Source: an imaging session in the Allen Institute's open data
# A seesaw between two groups of inhibitory neurons in the visual cortex of a mouse early in training

Most inhibitory neurons in this patch of primary visual cortex rose and fell together, but about one in twelve went its own way. These few cells needed a pattern on the screen, and they traded places with a larger group just under the brain's surface. While the mouse ran, one group was active when the other was quiet, even though the picture stayed the same. When the picture was finally removed, the few fell silent and the surface group rose higher than in any ten seconds of the task.

The mouse provided a second experiment by working for 35 minutes, quitting, and returning briefly near the end. The changes it ignored still reached its cortex and still checked its stride. When it came back to work, it did so with the surface group almost silent.

## The circuit and the experiment

Cortical inhibitory neurons come in several families. Parvalbumin cells restrain the cell bodies of excitatory neurons, and somatostatin cells restrain their dendrites. Cells making vasoactive intestinal peptide (VIP) mainly inhibit other inhibitory cells. Layer 1, the outermost layer, holds further types, including those marked by the gene NDNF. Other work shows that somatostatin and VIP cells inhibit each other and prefer high and low contrast respectively (Millman et al., 2020, eLife). In auditory cortex, somatostatin cells also inhibit layer 1 NDNF cells (Abs et al., 2018, Neuron).

In this five-month-old male, the calcium indicator jGCaMP8s was expressed in inhibitory neurons of all families. Eight planes, from 38 to 310 µm deep and each 400 µm across, were imaged about 11 times a second for an hour. They span layer 1 and layer 2/3 and yielded 433 cell bodies clear of the image edges. The recording does not reveal any cell's family, so every such assignment below is a guess. Activity is given as the percentage rise in fluorescence above a cell's baseline (ΔF/F), and differences as percentage points. Shading and error bars in the figures show standard errors.

The task was an early stage of change detection. A stationary striped grating stayed on the screen and turned by a right angle at unpredictable moments, 262 times in all, alternating between one orientation (0° or 180°) and the other (90° or 270°). A lick within a second earned water (a hit), and a premature lick postponed the change. The first five changes, and 12 that followed long runs of misses, came with a free drop. In the first 35 minutes the mouse hit 89 of 98 changes, with a median delay of 0.53 s. It also guessed heavily, spoiling 445 trials and licking at 6 of 14 sham changes. Over the next 21 minutes it hit one change and missed 119, running for more than half of that time. Soon after drinking a free drop, it hit 14 changes in under three minutes and quit again.

## 1. Thirty-seven cells work against the rest during running

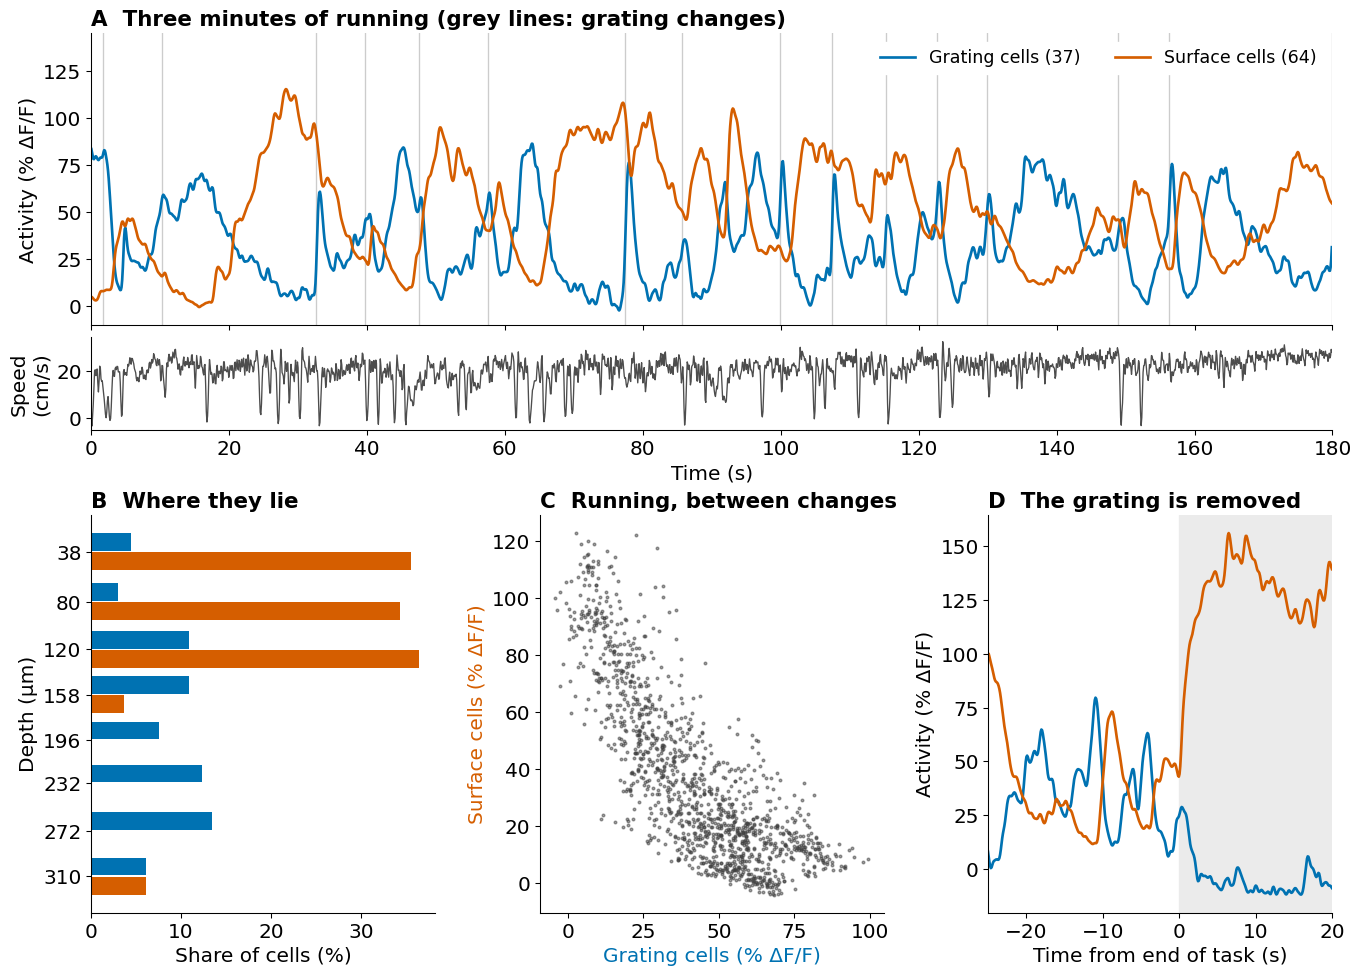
Among 396 of the cells, 98% of pairs were positively correlated. The remaining 37 formed a tight group of their own, scattered through all eight planes. I call them grating cells. Their strongest opponents were 64 surface cells, 59 of which lay in the top 120 µm, where they made up 35% of the population (panel B). Both groups were defined only by how their members fluctuated together. All 37 grating cells grouped together in each half of the hour, as did 56 and 53 of the surface cells, whose group has no sharp edge.

During running, and at least four seconds after any change, the two groups had a correlation of −0.71 (panels A and C). Traces shifted in time stayed within about ±0.17. Groups identified in the first half hour gave −0.69 in the later running. The opposition was widely shared, since 94% of pairs with one cell from each group were negatively correlated. Each swing lasted several seconds, and neither group measurably led the other.

Running speed did not explain the swings, as neither group followed it within a run (correlations of 0.02 and −0.09). Closed eyes are also unlikely, because the population identified the grating's orientation almost without error at both ends of the seesaw. Nor did the opposition come from the neuropil, the mesh of glowing fibres around each cell. The neuropil around the two groups rose and fell together (0.92), and the cells remained opposed even with its light left in (−0.46).

Outside running the seesaw was weaker: −0.37 while the mouse worked and −0.26 while it rested. In those states it appeared only after neuropil light was removed, so it is less certain there.

The probable mechanism is mutual inhibition. If arousal excites both groups during running, they must compete, and a small advantage for either is amplified. A third input that pushed them in opposite directions would look the same.

## 2. Removing the grating lifts the surface cells

The end of the task, when the protocol blanks the screen, gave an independent test, because it played no part in defining the groups. All 64 surface cells rose, from a mean of 36% to 134% (panel D above). Their highest ten-second average during the task had been 109%. About 70% of cells outside the two groups also rose, mostly by much less. Meanwhile 35 of the 37 grating cells fell, and their mean went from 35% to about zero. The mouse ran on with several short stops, and the rise was nearly complete while it still held its earlier speed of 23 cm/s.

The start of the session mirrored this. Grating cells were silent before the task although the mouse was running, and 34 of them rose when the first grating appeared. Surface cells were about nine-tenths as bright before the task as on the final blank screen. They faded once the grating appeared, although the mouse also stopped running then. Each transition happened just once.

These results suggest that an unchanging grating holds down much of the superficial inhibitory network for as long as it is shown. My guess is that the grating cells are somatostatin cells, driven by a large, strong pattern. The surface cells would then be the VIP and layer 1 cells that they inhibit. Since somatostatin and NDNF cells both target dendrites, the seesaw may switch which source of inhibition governs the dendrites of excitatory neurons.

## 3. Missed changes reach both the cortex and the legs

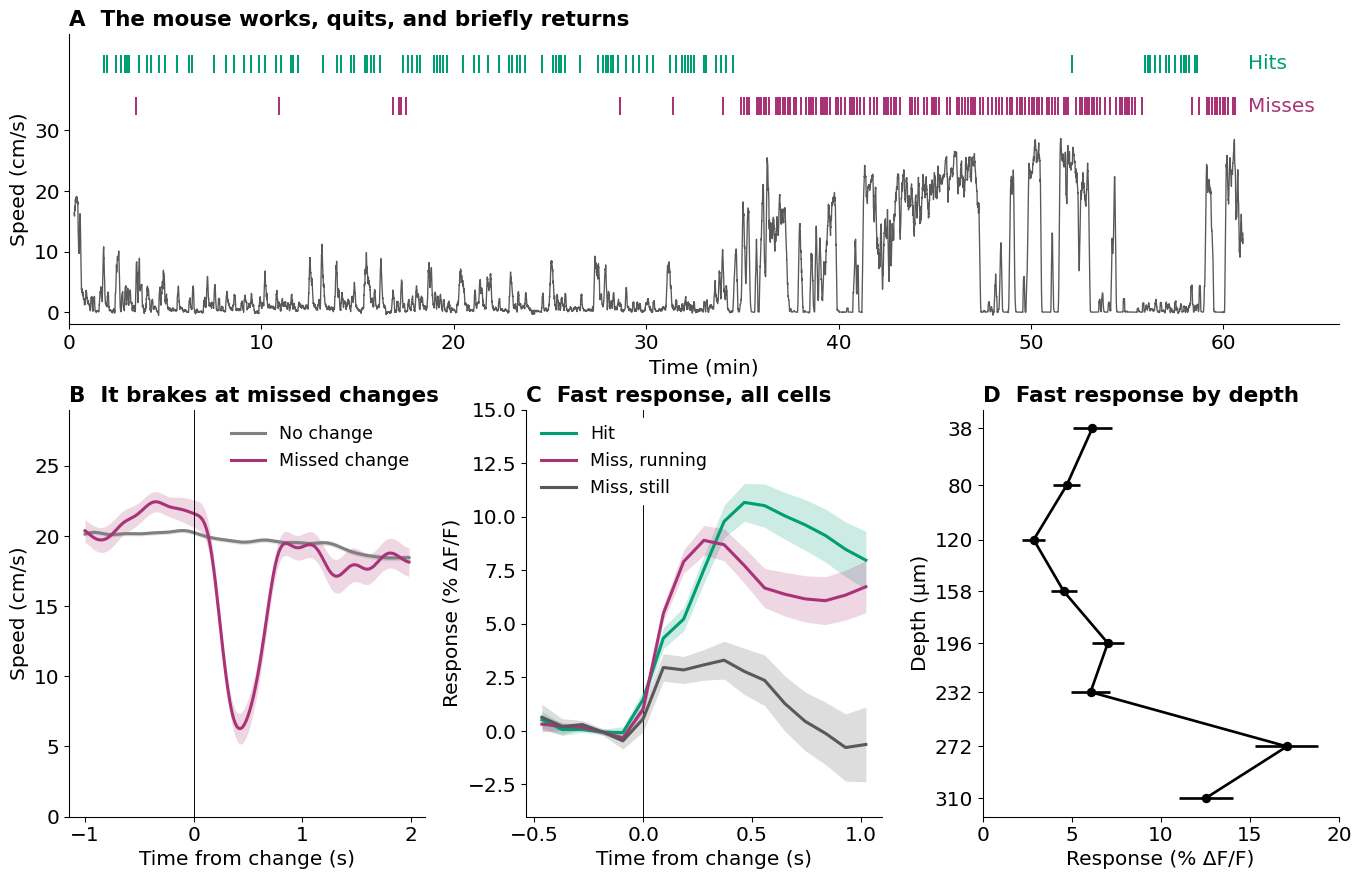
Inhibitory cells began responding within a tenth of a second of a change. In the first half second, 315 cells (73%) were reliably excited and 22 suppressed. The response stepped up sharply with depth (panel D), as it did in the neuropil. It averaged 4.5 points in the top 120 µm and 15 points at 272–310 µm, where 90% of cells responded. The deeper cells lie nearest layer 4 and probably receive more of its visual drive. All 37 grating cells responded, by 21 points on average, while surface cells averaged less than one.

Quitting did not remove this signal. In the first 0.2 s, before licking began, the population rose by 4.8 points on hits and 5.2 on the misses after the mouse had quit. Sham changes gave 0.5. By about half a second, the new orientation could be read from the cells on 97% of held-out hits and 98% of these misses.

The animal's state did matter (panel C). In the first 0.2 s, misses during running gave 6.7 points, more than hits, whereas misses during complete stillness gave only 2.9. Grating cells were nearly immune to this, responding by 15 to 18 points in all three conditions.

The wheel showed that the mouse still registered the changes (panel B). On 59 misses during fast running, its mean speed fell from 21 to 6 cm/s within 0.43 s and had largely recovered by 0.8 s. Speed dropped by more than half on 61% of these misses, against 8% of comparable moments without a change. The braking did not fade with repetition.

Many misses therefore probably reflect lost interest in water. The mouse had earned about 0.9 ml when it quit, and nine of the 12 later free drops drew no lick within five seconds. The brake could be a startle reflex or a remnant of the learned movement towards the spout. It need not pass through these cells, whose response size predicted neither the depth of braking nor the speed of licking.

## 4. Some changes tip the seesaw one way, then the other

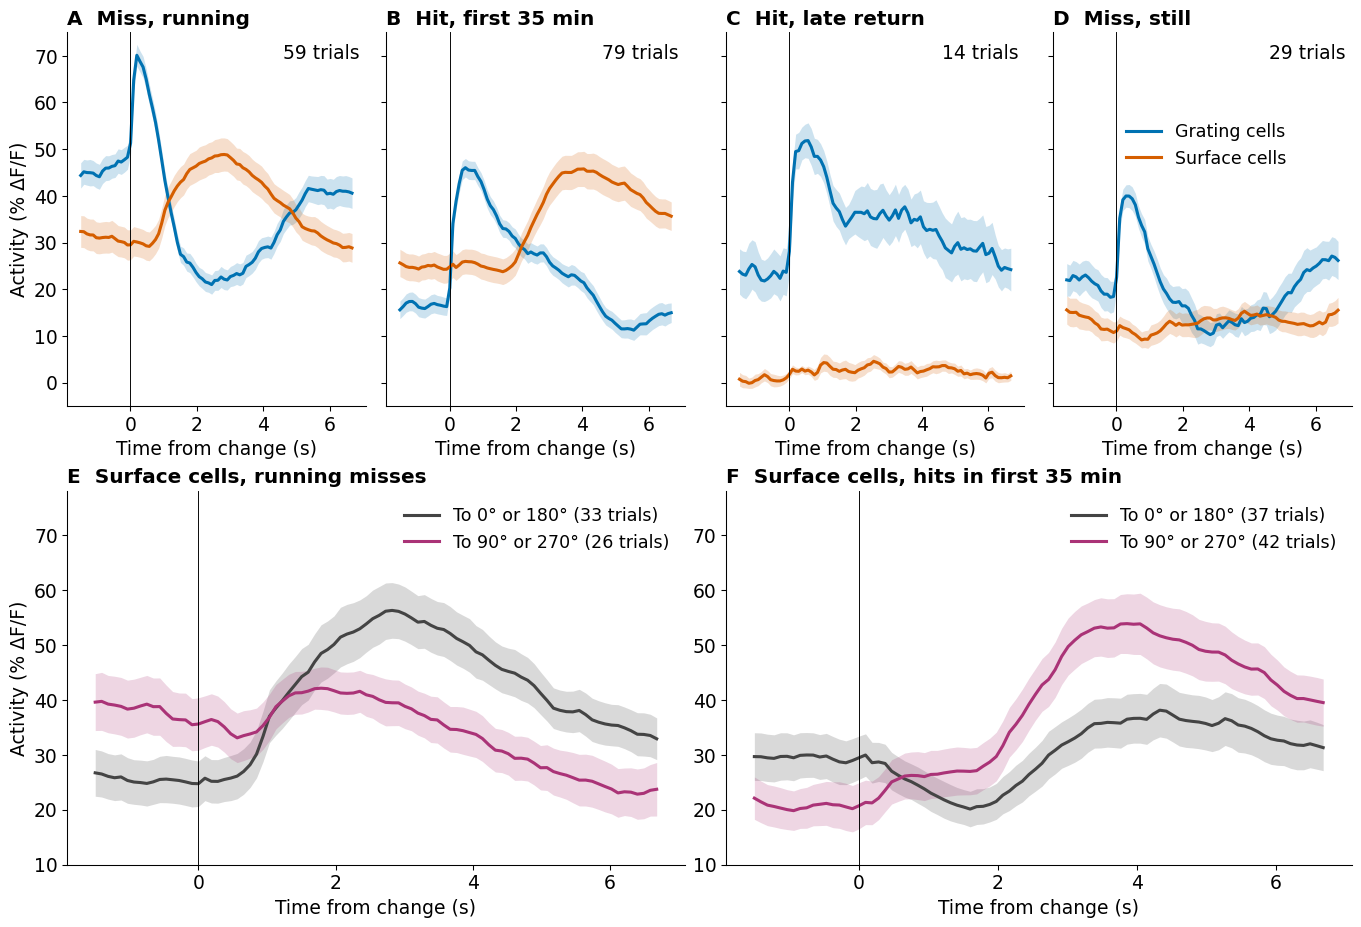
Surface cells answered a change seconds late. On running misses (panel A), grating cells fired first and then sank from their starting level of 47% to 21% at 2.4 s. As they sank, surface cells rose by an average of 19 points, reaching half of that at 1.2 s and peaking at 2.7 s. The sequence lasted about five seconds.

This slow wave did not need water, licking or braking. Twelve misses with little or no braking produced a full wave of 20 points, and 14 spontaneous brakes produced none (0 ± 4).

On hits in the first 35 minutes the wave was similar in size, 22 points, but came about 1.4 s later (panel B). Surface cells reached half their rise at 2.6 s, however long the mouse drank, and peaked at 4.0 s. Grating cells also stayed active for longer on these trials. VIP cells across the cortex are known to respond to reward (Szadai et al., 2022, eLife), but these surface cells showed no prompt response to water.

Unexpectedly, each wave came mostly from one direction of change. On running misses, surface cells rose by 29 ± 5 points after turns to 0° or 180°, but by only 2 ± 5 after turns to 90° or 270° (panel E). On early hits the preference was reversed, at 7 ± 4 against 32 ± 6 (panel F). Different starting levels explain only part of these gaps. The two waves may therefore have different causes.

A plausible account is that a change delivers a pulse of arousal, which surface cells can express only once the grating cells' burst subsides. The reversal suggests that their visual input also shifts with state or gaze. Release from inhibition alone seems insufficient. When the mouse stayed motionless (panel D), grating cells still dipped by about 10 points, yet surface cells gave no clear wave.

## 5. The mouse can do the task with its surface cells quiet

During the late return to work, surface cells averaged 3%, against 26% in the first working period. They were already quiet as the mouse rested beforehand. Between 2.5 and 4 s after a hit they stood at 4%, where they had earlier reached 43% (panel C above). Yet the mouse was catching changes, if more slowly (0.65 s), and the grating cells responded as strongly as before.

The cells had not bleached or drifted out of focus. Within a minute the mouse ran again and they averaged 53%, and the last four running misses all produced large waves. The mouse did move less on the late hits, but nine early hits with similarly little movement still brought surface cells to 32%.

This was one short episode, and the evidence is firmer for the low overall level than for a smaller wave as such. The wave had also been shrinking, from 31 points in the first quarter of the early hits to 9 in the last. Even so, strong activity in this group was not required for detecting a change or collecting the reward. My guess is that these cells report arousal, perhaps through acetylcholine, and that a nearly sated mouse worked calmly. No pupil measurement was available to test this.

## 6. A middle band of cells follows running and favours one grating

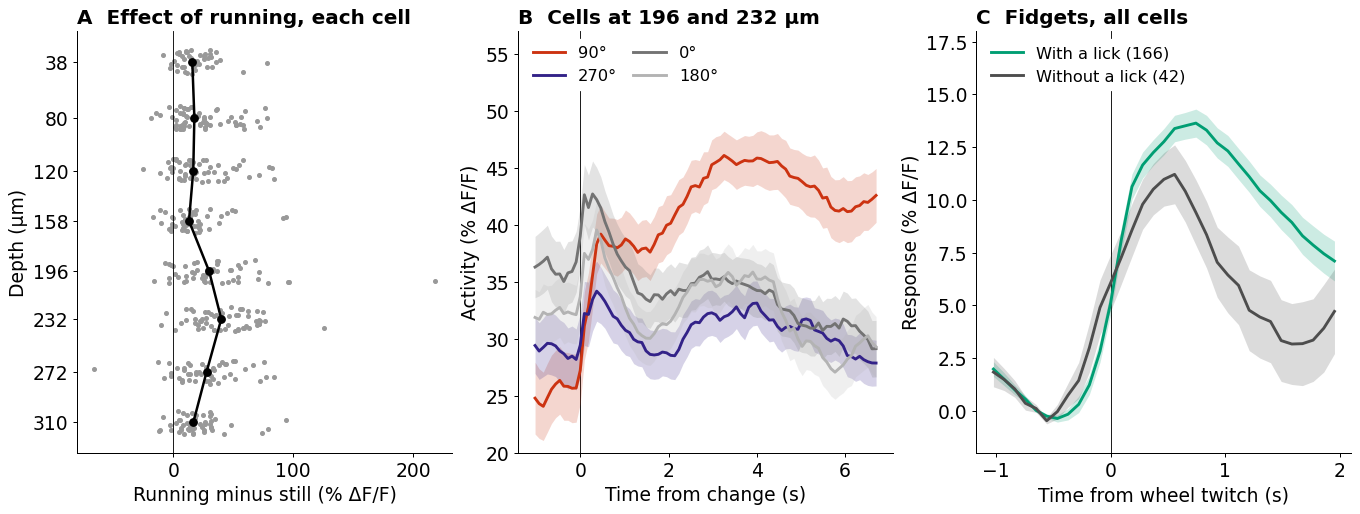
Running reliably raised activity in 338 cells (78%) and lowered it in 15, few of which also dimmed with neuropil light left in. It lifted both ends of the seesaw by a median of 21 to 22 points. This agrees with the finding that running excites all the main inhibitory families during visual stimulation (Pakan et al., 2016, eLife). The effect was largest in a band at 196–232 µm, with a median of 34 points against 15 in the planes above (panel A). Unlike surface cells, the band split when the grating was removed: about a third of its cells rose by over 30 points, and an eighth fell that far.

The band had an unexpected preference (panel B). The gratings at 90° and 270° have the same orientation and should differ only in where the light and dark stripes fall. Yet 67 of the band's 110 cells preferred 90°, and only 12 preferred 270°. The difference grew over about three seconds. The band then stood at 44% for that one grating and 31–33% for the other three. In the working period it was still twice as active 12 to 20 s after the change (26% against about 12%).

Mean running speed was the same for the two gratings. The preference was large during running (63% against 41%) and uncertain at rest (19% against 14%). Shallower cells leaned the same way by half as much, and the neuropil also favoured 90°, suggesting a shared input. Across all depths, 211 cells distinguished 90° from 270°, more than the 173 that distinguished the two orientations. Only about 20 distinguished 0° from 180°.

These cells may signal the lasting brightness of their part of the screen. Mouse eyes move mostly sideways, which would scramble stripe position for vertical stripes but preserve it for horizontal ones. If 90° and 270° are the horizontal pair, that could explain why only they were told apart so widely. This is a guess: a map of stripes might produce a gradient across the band, and its cells showed none. A difference in pupil size between the gratings remains possible.

## 7. Guesses come with a movement signal as large as a real change

While working, the mouse licked prematurely about every three seconds. Across 308 well-separated guesses, inhibitory activity began to climb about 0.4 s before the tongue reached the spout, and 335 cells took part. This looks like a cortex mistakenly seeing a change, but the wheel points to a simpler cause.

Guesses often began with a twitch of the body, about 0.2 s before the lick. Twitches with a lick raised the population by 12 points, and twitches without one by 10 (panel C above). Real changes gave 7 points over the same interval. A tenth of a second before a guess, the cells predicted it with a score of 0.85, where 0.5 is chance and 1 is perfect. The wheel alone scored 0.84. Half a second before, both scored only 0.60.

The signal is probably a copy of the movement or of the arousal that accompanies it, although eye movements across the stripes could contribute. The total amount of inhibitory activity here cannot tell a change in the world from a fidget, but its pattern across cells can (a score of 0.99).

## 8. Two cells with rules of their own

One cell at 38 µm was nearly silent for the hour, with a median activity of 2%. Once, during a short bout of stepping, it rose above 300% in a burst lasting about eight seconds. Its neuropil rose by only 15 points, and the surface group was then near the top of its range. This cell may have a threshold so high that only exceptional arousal crosses it.

A cell at 272 µm reversed the usual effect of running, falling from 94% at rest to 28%, though the fall shows only once light from its brightening neuropil is removed. It rose by 79 points after hits but only 17 after running misses, so it seems to favour events that occur while the mouse stays put. Some molecular subtypes of inhibitory neuron are known to be most active in stationary states (Bugeon et al., 2022, Nature), and this may be one of them.

## What one session can show

All of this comes from one hour in one mouse, so none of it can be attributed to learning. The focus drifted by 4 to 11 µm, and most misses came later than most hits, which makes slow comparisons less secure than those made within seconds. The firmest result is the seesaw during running. Molecular identification of these cells would test the main guess directly: the 37 grating cells should express somatostatin, and their opponents at the surface should mostly express VIP or NDNF.

